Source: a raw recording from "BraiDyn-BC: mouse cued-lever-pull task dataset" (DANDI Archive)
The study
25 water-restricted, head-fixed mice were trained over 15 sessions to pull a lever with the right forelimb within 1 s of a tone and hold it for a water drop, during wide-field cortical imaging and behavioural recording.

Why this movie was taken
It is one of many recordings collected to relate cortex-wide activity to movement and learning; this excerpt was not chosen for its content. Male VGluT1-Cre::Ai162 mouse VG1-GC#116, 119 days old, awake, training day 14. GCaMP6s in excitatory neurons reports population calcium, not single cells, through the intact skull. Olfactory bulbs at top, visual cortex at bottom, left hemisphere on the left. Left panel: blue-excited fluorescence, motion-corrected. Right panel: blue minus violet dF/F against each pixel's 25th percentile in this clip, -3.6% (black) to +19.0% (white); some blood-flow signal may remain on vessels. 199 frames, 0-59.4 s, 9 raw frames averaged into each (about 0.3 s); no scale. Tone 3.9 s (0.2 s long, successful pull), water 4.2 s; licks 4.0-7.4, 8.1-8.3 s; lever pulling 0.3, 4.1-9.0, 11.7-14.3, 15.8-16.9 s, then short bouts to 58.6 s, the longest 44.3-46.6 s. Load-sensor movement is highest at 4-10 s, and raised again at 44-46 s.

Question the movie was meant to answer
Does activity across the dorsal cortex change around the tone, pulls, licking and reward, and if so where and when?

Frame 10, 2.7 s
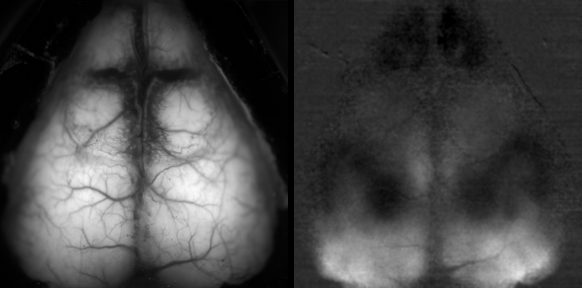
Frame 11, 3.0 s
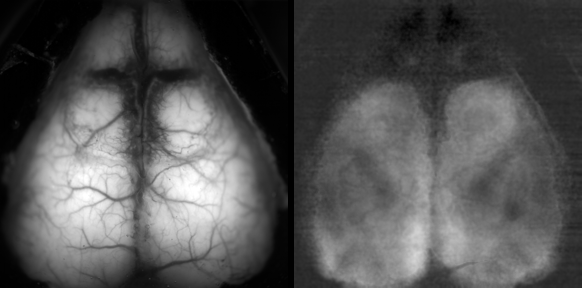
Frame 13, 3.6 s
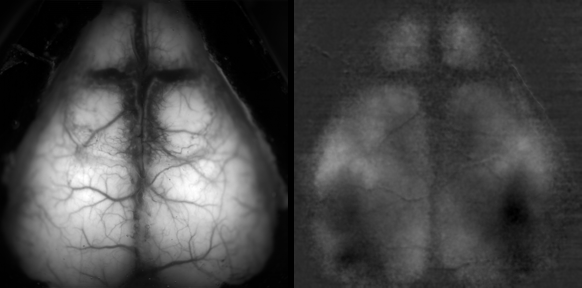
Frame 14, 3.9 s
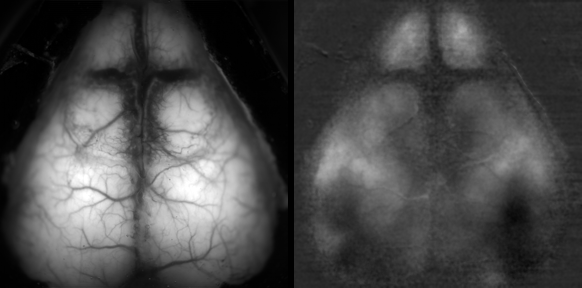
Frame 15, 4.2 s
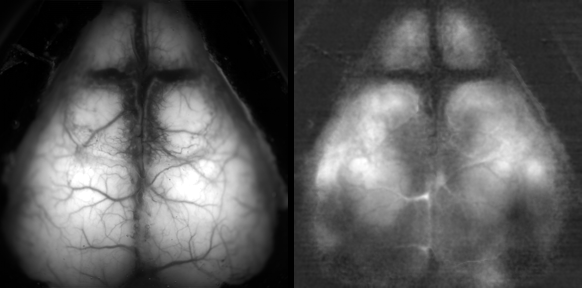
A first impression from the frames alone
Visual activation often comes about 0.4-1.4 s before a lever bout, then falls as the bout starts. Seen: visual activity at 2.7, 28.5, 30.6, 36.6, 39.3, 43.8, 47.4, 53.7 and 57.0 s. Bouts were logged at 4.1, 28.9, 31.6, 37.1, 40.0, 44.3, 48.4, 54.8 and 58.3 s. Visual cortex is at or below reference at 32.1 and 37.2 s, around or just after bouts. The notes found no consistent visual change across onset, but a signal that rises early and falls at onset could cancel in that comparison. Counter-examples: visual cortex is dark at 50.7 s before the 51.5 s bout, the 42.3 s flash leads its next bout by 2 s, and visual cortex is active at 55.8 s as a bout ends. Inference: a posterior state could open a window for self-initiated movement, or eye movement or an arousal shift could precede the limb. Bouts are frequent, so chance alignment is a serious alternative.

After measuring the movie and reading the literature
Visual-cortex flashes do not reliably precede lever pulls
In this mouse the visual cortex lights up in brief flashes while the limb area is quiet, but only 3 of 16 uncued lever bouts followed a large flash, no more pulls followed flashes than followed similar quiet moments without one, and none of five other recordings showed visual activity raised before pulls above chance.

The test the reader's idea most needs, pupil and eye position over whole sessions, could not be run here. Those that could be run do not support it, though one of three peak counts favours it (p=0.026).

The flashes are real. V1 brightens abruptly at 2.7, 28.5, 30.6, 39.3 and 42.3 s, by 7-13 points in one 0.3 s frame, and fades within about a second. They show in uncorrected fluorescence and cover visual cortex rather than vessels. Four are followed by a bout within 0.4-1.4 s, one being the cued pull. Only 3 of 16 uncued bouts follow a large flash, and these three make the whole average rise. V1 falls across onset in 8 of 16.

Mean V1 before uncued bouts is no higher than before shifted bouts (p=0.38), and 0 of 5 other movies shows a rise. Retrosplenial cortex is not raised either. The shift test sees the limb-cortex dip and rise. With artificial flashes before half the bouts it would succeed in 92% of runs, but with a quarter in only 58%. A frequent lead is therefore unlikely; an occasional one stays open.

Why did it look convincing? Bouts come every few seconds, and limb cortex dips before them, which makes visual cortex look relatively bright. In this mouse flashes also fall in such dips: 5 of 5 here, 11 of 13 over three sessions. In three other mice it was 1 of 5, so I claim this for one mouse only. After a limb-quiet flash, a bout follows within 1.5 s in 4 of 5 cases, against 80% at limb-quiet moments without one; over all movies, 60% against 60%, n=20. No choice of window or limit changed this (lowest p=0.07). That flashes and bouts share a quiet state is inferred.

Processing could affect details. Averaging nine raw frames blurs onsets to 0.3 s. Clip-based baselines change levels but not the timing of a one-frame rise. Subtraction cannot make the rise seen in raw fluorescence. The greatest limit is the excerpt: one minute, chosen around a tone, holds five flashes.

The source paper reports visual activity following pupil dilation, and no visual lead in the text read. In the nearest study opened, limb cortex was most informative about coming pulls and visual cortex latest. A visual burst motif is already described elsewhere. What is left is a one-mouse lead about flash timing.

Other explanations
1. A posterior state opens a window for self-initiated pulls; about 6%. For: three uncued bouts follow flashes by 0.4-1.0 s; one peak-count setting p=0.026. Against: no rise above shifted bouts, no added prediction over S1-low moments, 0 of 5 other movies. A weak effect is not excluded (58% power at a quarter of bouts).
2. Eye movement, blink or arousal shift makes the flash and also precedes the limb; about 9% as a true lead, plausible as the cause of flashes alone. Untested: no eye or pupil data here, and load-sensor values are 2 s means.
3. A learned lead specific to this late session of this mouse; under 5%. Absence on days 4 and 5 does not exclude it; the within-movie V1 tests do not support it.
4. Imaging or blood-flow artefact; under 5%. Against: area-specific, one-frame rise in uncorrected blue fluorescence, not confined to vessels. The violet channel could not be viewed separately.
5. Misleading contrast: visual cortex looks relatively bright before bouts because limb S1 dips. This is shown, and may explain part of the impression.

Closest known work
PMC9671502 (Mitelut 2022; opened, keyword passages) is nearest. Same: head-fixed mice, wide-field calcium imaging, self-initiated lever pulls. Differs: limb S1 was the most informative area and visual cortex predicted pulls latest; no visual flash is described in the passages read. Its phase-locking of pulls to slow cortical activity fits bouts following limb-S1 lows here.
PMC12871110 (Shank3 preprint; opened, keyword passages). Same: intact-skull wide-field imaging, spontaneous forepaw movement, a localised visual-cortex burst motif. Differs: GCaMP7f, no lever; the genotype difference in visual motifs around movement was not significant.
PMC12307678 (source; opened in part).
PMC9534749 and PMC10506534 (abstracts only): saccade responses in mouse V1, a lead for the cause of flashes.
PMC10120783 (abstract only): M2 in internally driven locomotion.
Left as possibly new: only the timing of visual flashes to limb-cortex lows in one mouse; I did not establish its novelty.

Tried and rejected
V1 aligned to uncued onsets with circular shifts (null); lag scan with 1.5 and 2.5 s gaps (null for V1; limb-S1 control positive in 2 of 5 movies at 1.5 s); peak counts at three prominences (one nominally positive); flash-to-bout waits against random gap times (main p=0.34, all p=0.38); matching on limb-S1 level; two retrosplenial regions (no rise); added-flash power test. A general claim that flashes start at limb-S1 lows in all mice was dropped after a check. Limits: regions placed by eye at the same coordinates (10 px shift in one movie), p-values uncorrected unless stated, shift null assumes stationarity and few bouts, one minute per session.
Not run because data are absent: pupil and eye alignment, full 30-minute sessions, rest sessions.

